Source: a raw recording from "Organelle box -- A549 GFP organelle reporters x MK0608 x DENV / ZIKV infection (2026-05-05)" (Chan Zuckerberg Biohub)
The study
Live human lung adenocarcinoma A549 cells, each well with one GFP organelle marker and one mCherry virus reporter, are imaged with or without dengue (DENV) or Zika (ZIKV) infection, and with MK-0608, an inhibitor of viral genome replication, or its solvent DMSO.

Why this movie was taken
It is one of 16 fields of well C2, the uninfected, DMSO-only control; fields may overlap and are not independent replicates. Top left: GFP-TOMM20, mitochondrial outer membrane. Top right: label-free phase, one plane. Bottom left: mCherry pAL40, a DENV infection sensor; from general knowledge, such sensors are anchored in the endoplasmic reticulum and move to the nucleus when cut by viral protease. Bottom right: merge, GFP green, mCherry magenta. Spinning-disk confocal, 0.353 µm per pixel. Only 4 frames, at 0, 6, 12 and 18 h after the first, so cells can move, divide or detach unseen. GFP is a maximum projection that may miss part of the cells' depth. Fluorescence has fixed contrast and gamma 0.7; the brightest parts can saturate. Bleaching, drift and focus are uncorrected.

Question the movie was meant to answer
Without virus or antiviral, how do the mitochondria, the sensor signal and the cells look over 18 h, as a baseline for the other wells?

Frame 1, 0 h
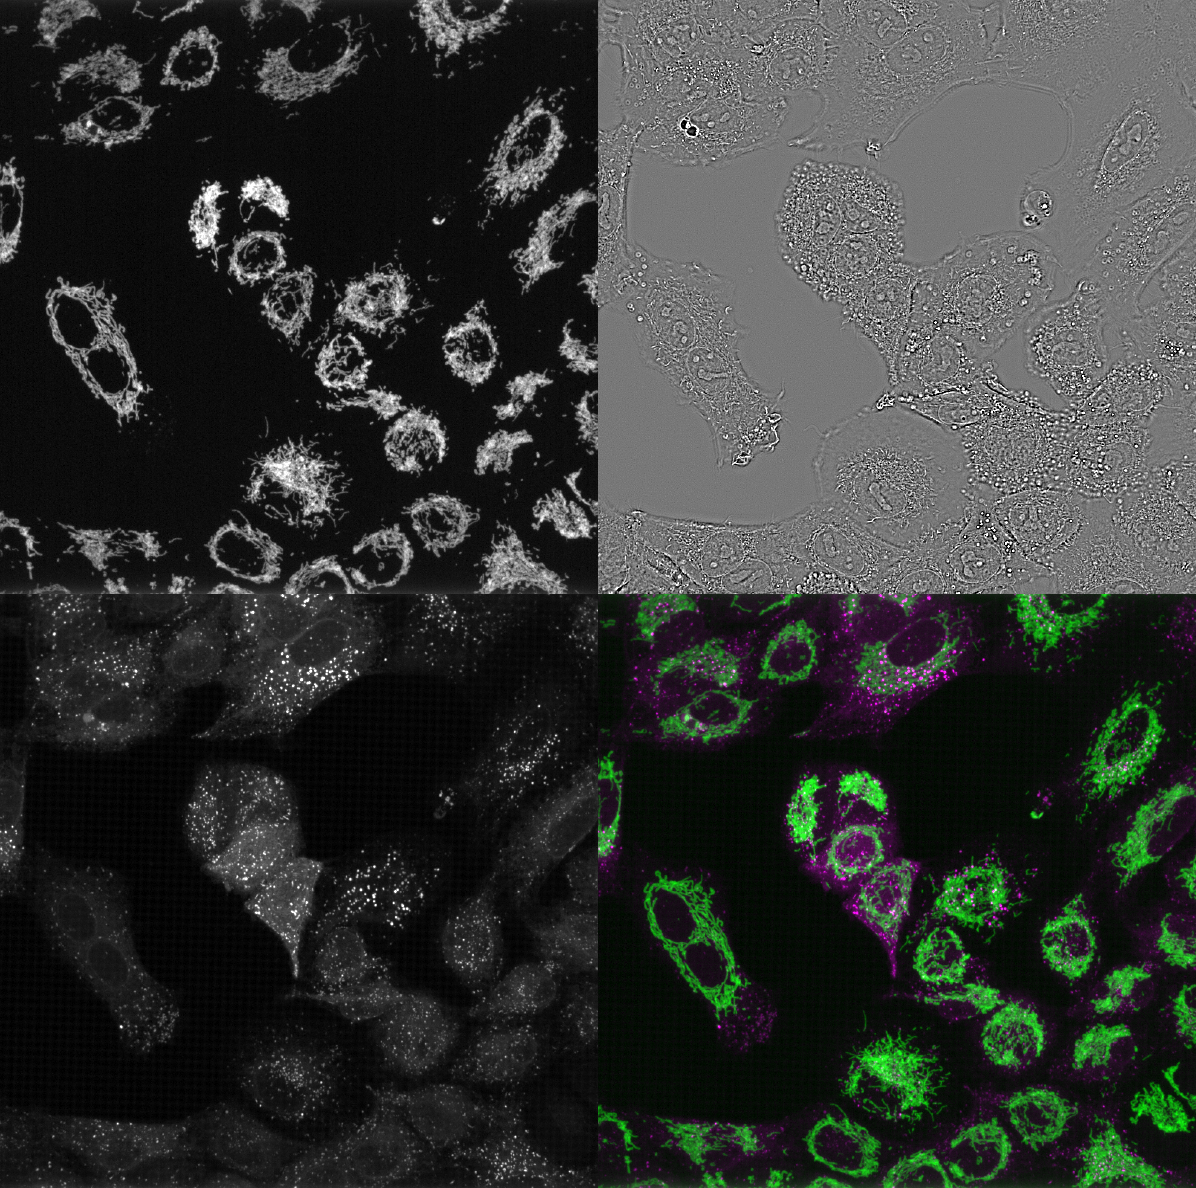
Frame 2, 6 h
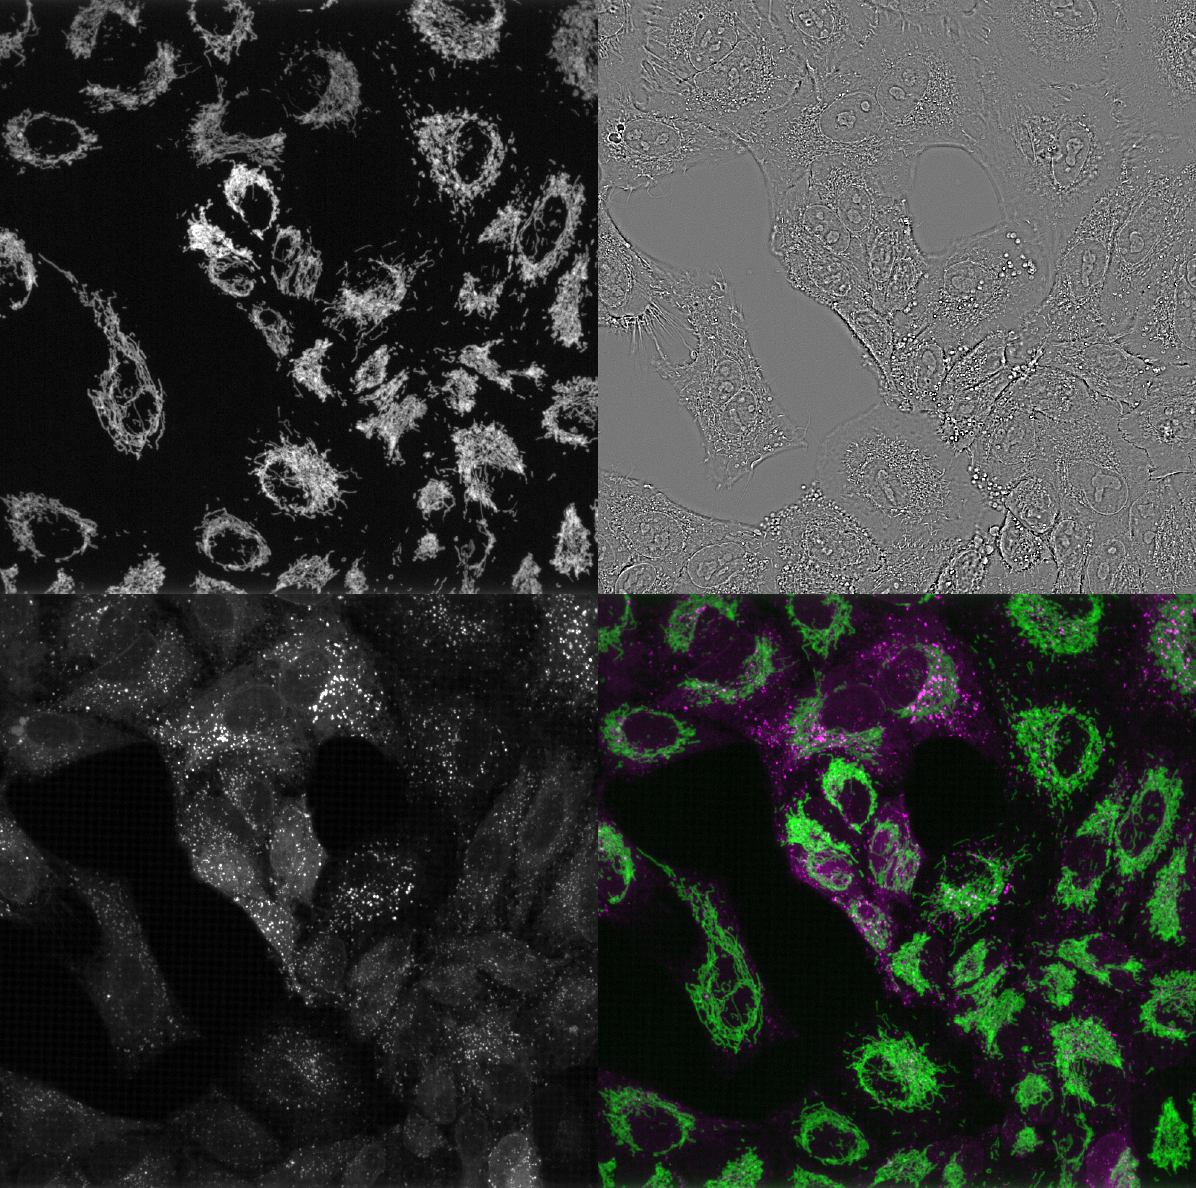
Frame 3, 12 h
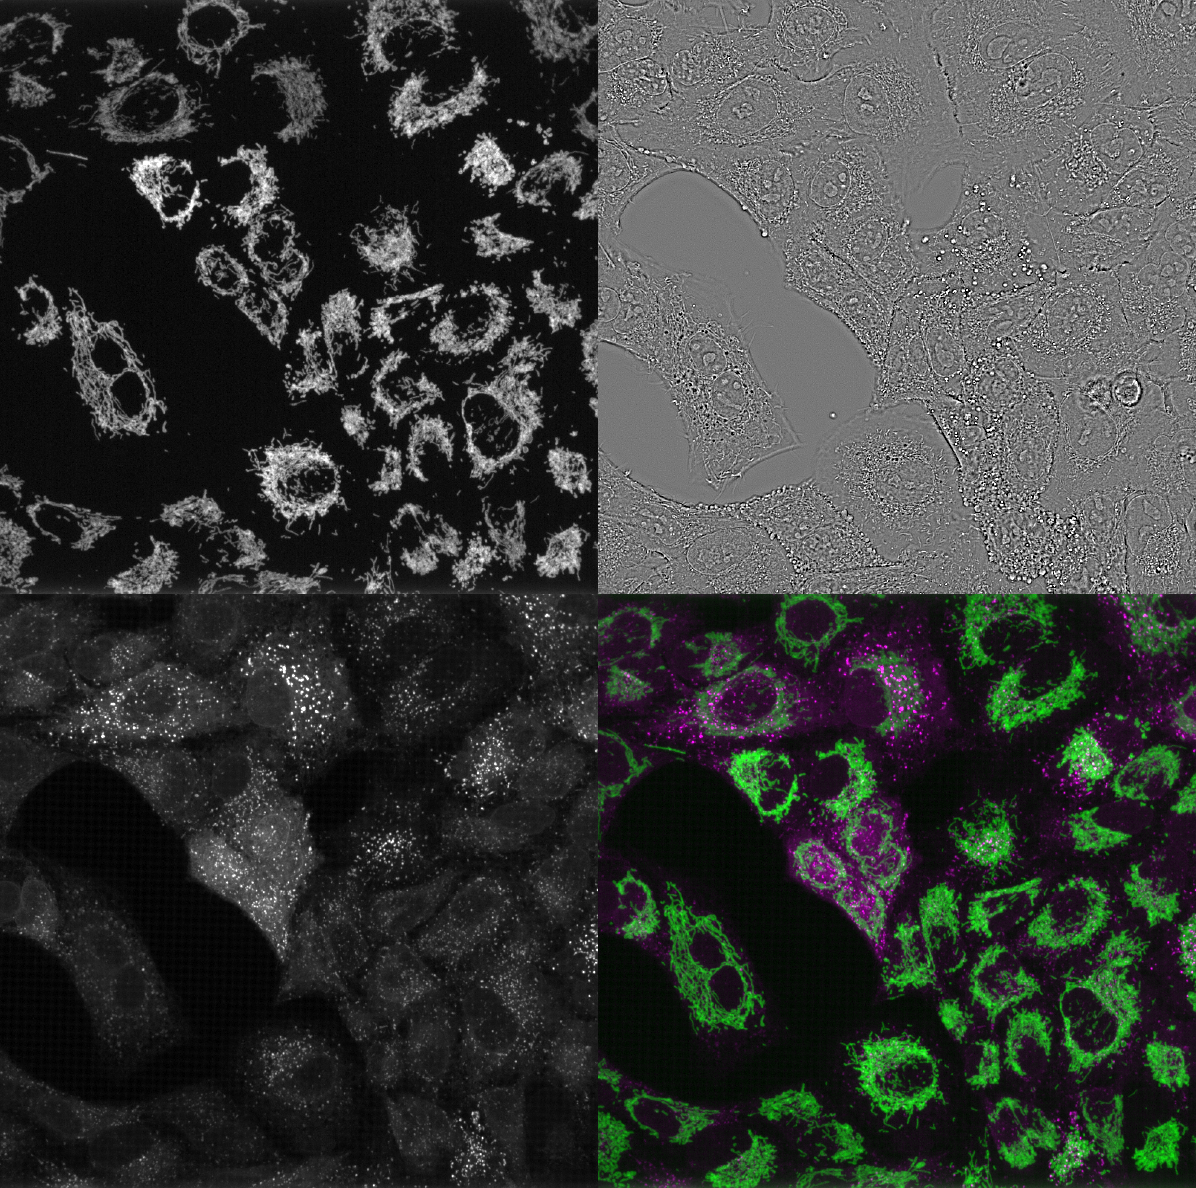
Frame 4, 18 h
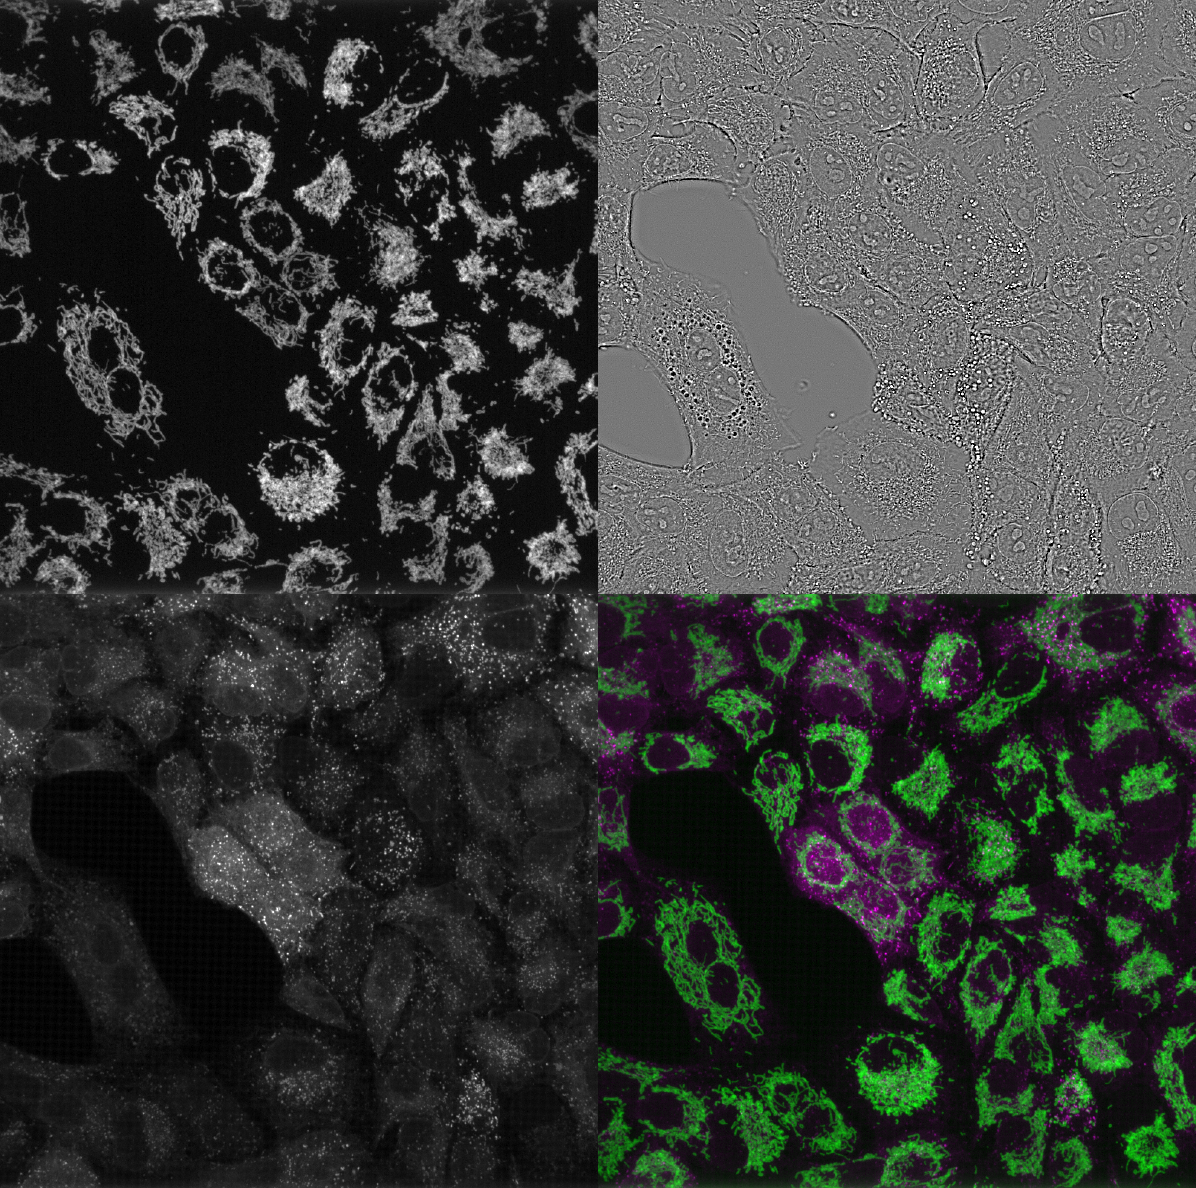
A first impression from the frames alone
Binucleate cell accumulates round inclusions while its mitochondria become a looped mesh. Phase shows dark round inclusions around both nuclei: about 20 at 12 h and about 60 at 18 h by the earlier counts. Over the same interval its TOMM20 network goes from long aligned threads to a looser mesh with open loops, and TOMM20 is dimmer at the inclusions than beside them. Lipid droplets or vacuoles may be pushing mitochondria aside, or the network may be remodelling around a new organelle load. In other cells mitochondria often contact lipid droplets. Neither virus nor drug can be the cause here, so this stress-like or storage phenotype could be mistaken for an infection effect in other wells. The inclusions are visible; their identity and any causal link are inference.

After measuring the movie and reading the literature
Uninfected cancer cell fills with likely fluid vacuoles
Between 6 and 18 hours one uninfected, solvent-only lung cancer cell with two nuclei gained dozens of small round bodies that look more like watery vacuoles than fat droplets, and its mitochondrial network, already unusually open before they appeared, opened further.

In one cell of one movie, dark round bodies accumulate. The strict count inside its outline is 0, 0, 20, 59 at 0, 6, 12 and 18 h. Contrast also rose across the field and dark detections elsewhere went up somewhat, so I rescaled the threshold to each frame: the cell still gives 0, 0, 17, 40. Sharp nucleoli at all times make focus an unlikely cause, but a single phase plane cannot exclude bodies lying out of plane earlier.

What they are was not tested. Their centres are dark with a bright rim, opposite to bead-like bodies in the same frame and to the bright nucleoli. This favours watery vacuoles over lipid droplets. Lysosomes are described as high-index, so swollen endolysosomes or macropinosomes are the likelier source; this is inference.

The mitochondrial claim must be narrowed. Gaps grow from 12% to 21% of the TOMM20 footprint while the medians of other cells stay at 7 to 9%. But the cell was already at the 95th percentile at 0 h, before strong bodies were detected, and remained more aligned than most cells at 18 h. It did not turn from threads into mesh because of the inclusions. TOMM20 is dimmer at the bodies: clearly at 18 h (about four null standard deviations), weakly at 12 h, when one shifted control came close. Gaps contain bodies only somewhat more often than chance, and shifted controls nearly match. Space exclusion would suffice; remodelling by the vacuoles is not shown.

Repetition is limited. By eye, similar bodies occur in 2 of 5 other movies. An automatic per-cell rule finds neither, and flags only the target and one uninspected object in C3_4. In a C2_9 cell the TOMM20 dip was absent at 12 h and only suggestive at 18 h.

Processing matters. The GFP is a maximum projection set against one phase plane, so overlying mitochondria can hide a dip and depth relations are unknown. Clipped phase values and the fixed display affect sizes and counts. Four frames at 6 h steps cannot order vacuolation and network opening. These could distort the link, but are unlikely to create dozens of round bodies in one cell only.

The record reports none of this and has no paper. The nearest paper opened, PMC10803372, vacuolates A549 by drug and scores under 3% of DMSO cells as vacuolated, so a rare vacuolated control is expected. Zika infection can also cause vacuolation. The useful remainder is a caution: in this setup a vacuolated cell alone is not proof of infection. Its background rate remains to be counted.

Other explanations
1. Lipid droplets, about 20%. For: round, perinuclear, about 1 µm. Against: opposite sign to the beads in the same frame; but sign can invert out of plane and the beads' identity is inferred.
2. Focus or contrast change alone, about 8%. For: one phase plane; frame contrast rose and dark detections elsewhere rose too. Against: nucleoli stay sharp and the rise survives scaling. Bodies hidden in another plane at 0 and 6 h cannot be excluded.
3. Mitochondrial opening independent of vacuoles, about 50%, compatible with the main explanation. For: gap share at the 95th percentile before any strong body was detected, continuing cell spreading (footprint 5103 to 7997 px). Against: largest rise at 18 h, with a TOMM20 dip.
4. Imaging light, ageing medium, DMSO or reporter expression: cannot tell, no unlit, solvent-free or unlabelled control.
5. Virus or MK-0608: excluded for this well by the recorded design, barring mislabelling.

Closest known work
Nearest: PMC10803372 (opened in passages). p38 inhibitors vacuolate A549 and other lines through PIKfyve and late-endosome/lysosome swelling; its legend says under 3% of DMSO-treated cells were vacuolated at 24 h. Same: phase-visible vacuoles, a small background under DMSO. Different: drug-induced, and no followed control cell with TOMM20 in the passages read. Left as new: only one binucleate vehicle cell followed over 18 h with its mitochondria.
PMC9267113 (opened in passages): Jaspine B, macropinosome-derived vacuoles in A549; same line, drug-induced.
PMC4329815 (opened in passages): review of phase-lucent vacuoles from disturbed macropinocytosis; notes that macropinocytosis is constitutive in many transformed cells. Same kind of vacuole, induced settings.
PMC7948989 (opened in passages): vacuoles from macropinocytosis with LY6D or etoposide senescence; not A549 in the passages read.
PMC7508361 (opened in passages): Zika-infected myoblasts vacuolate, ER-linked; relevant as a possible confusion.
PMC12369006 (opened, one passage): lysosomes have high refractive index, which argues against unswollen lysosomes.
PMC6169148 and PMC6150535: abstracts only.

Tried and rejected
The area-based chance for gaps (14%) was an unfair null, replaced by random-point and shifted nulls. The windowed search picked out the main cell (15, 22) and C2_9 (12) but not C3_10; the per-cell rule missed both. My first version called the rest of the field flat and said shifting always removes the TOMM20 dip; both were too strong. A check gave no output and was rerun as a check. Mean TOMM20 grey in the zone showed no clear trend (83.1, 72.6, 76.3, 72.1). A link to binucleation is untestable with one cell. Searches 20, 26 and 28 showed no report of the same event in untreated A549 in titles or abstracts.

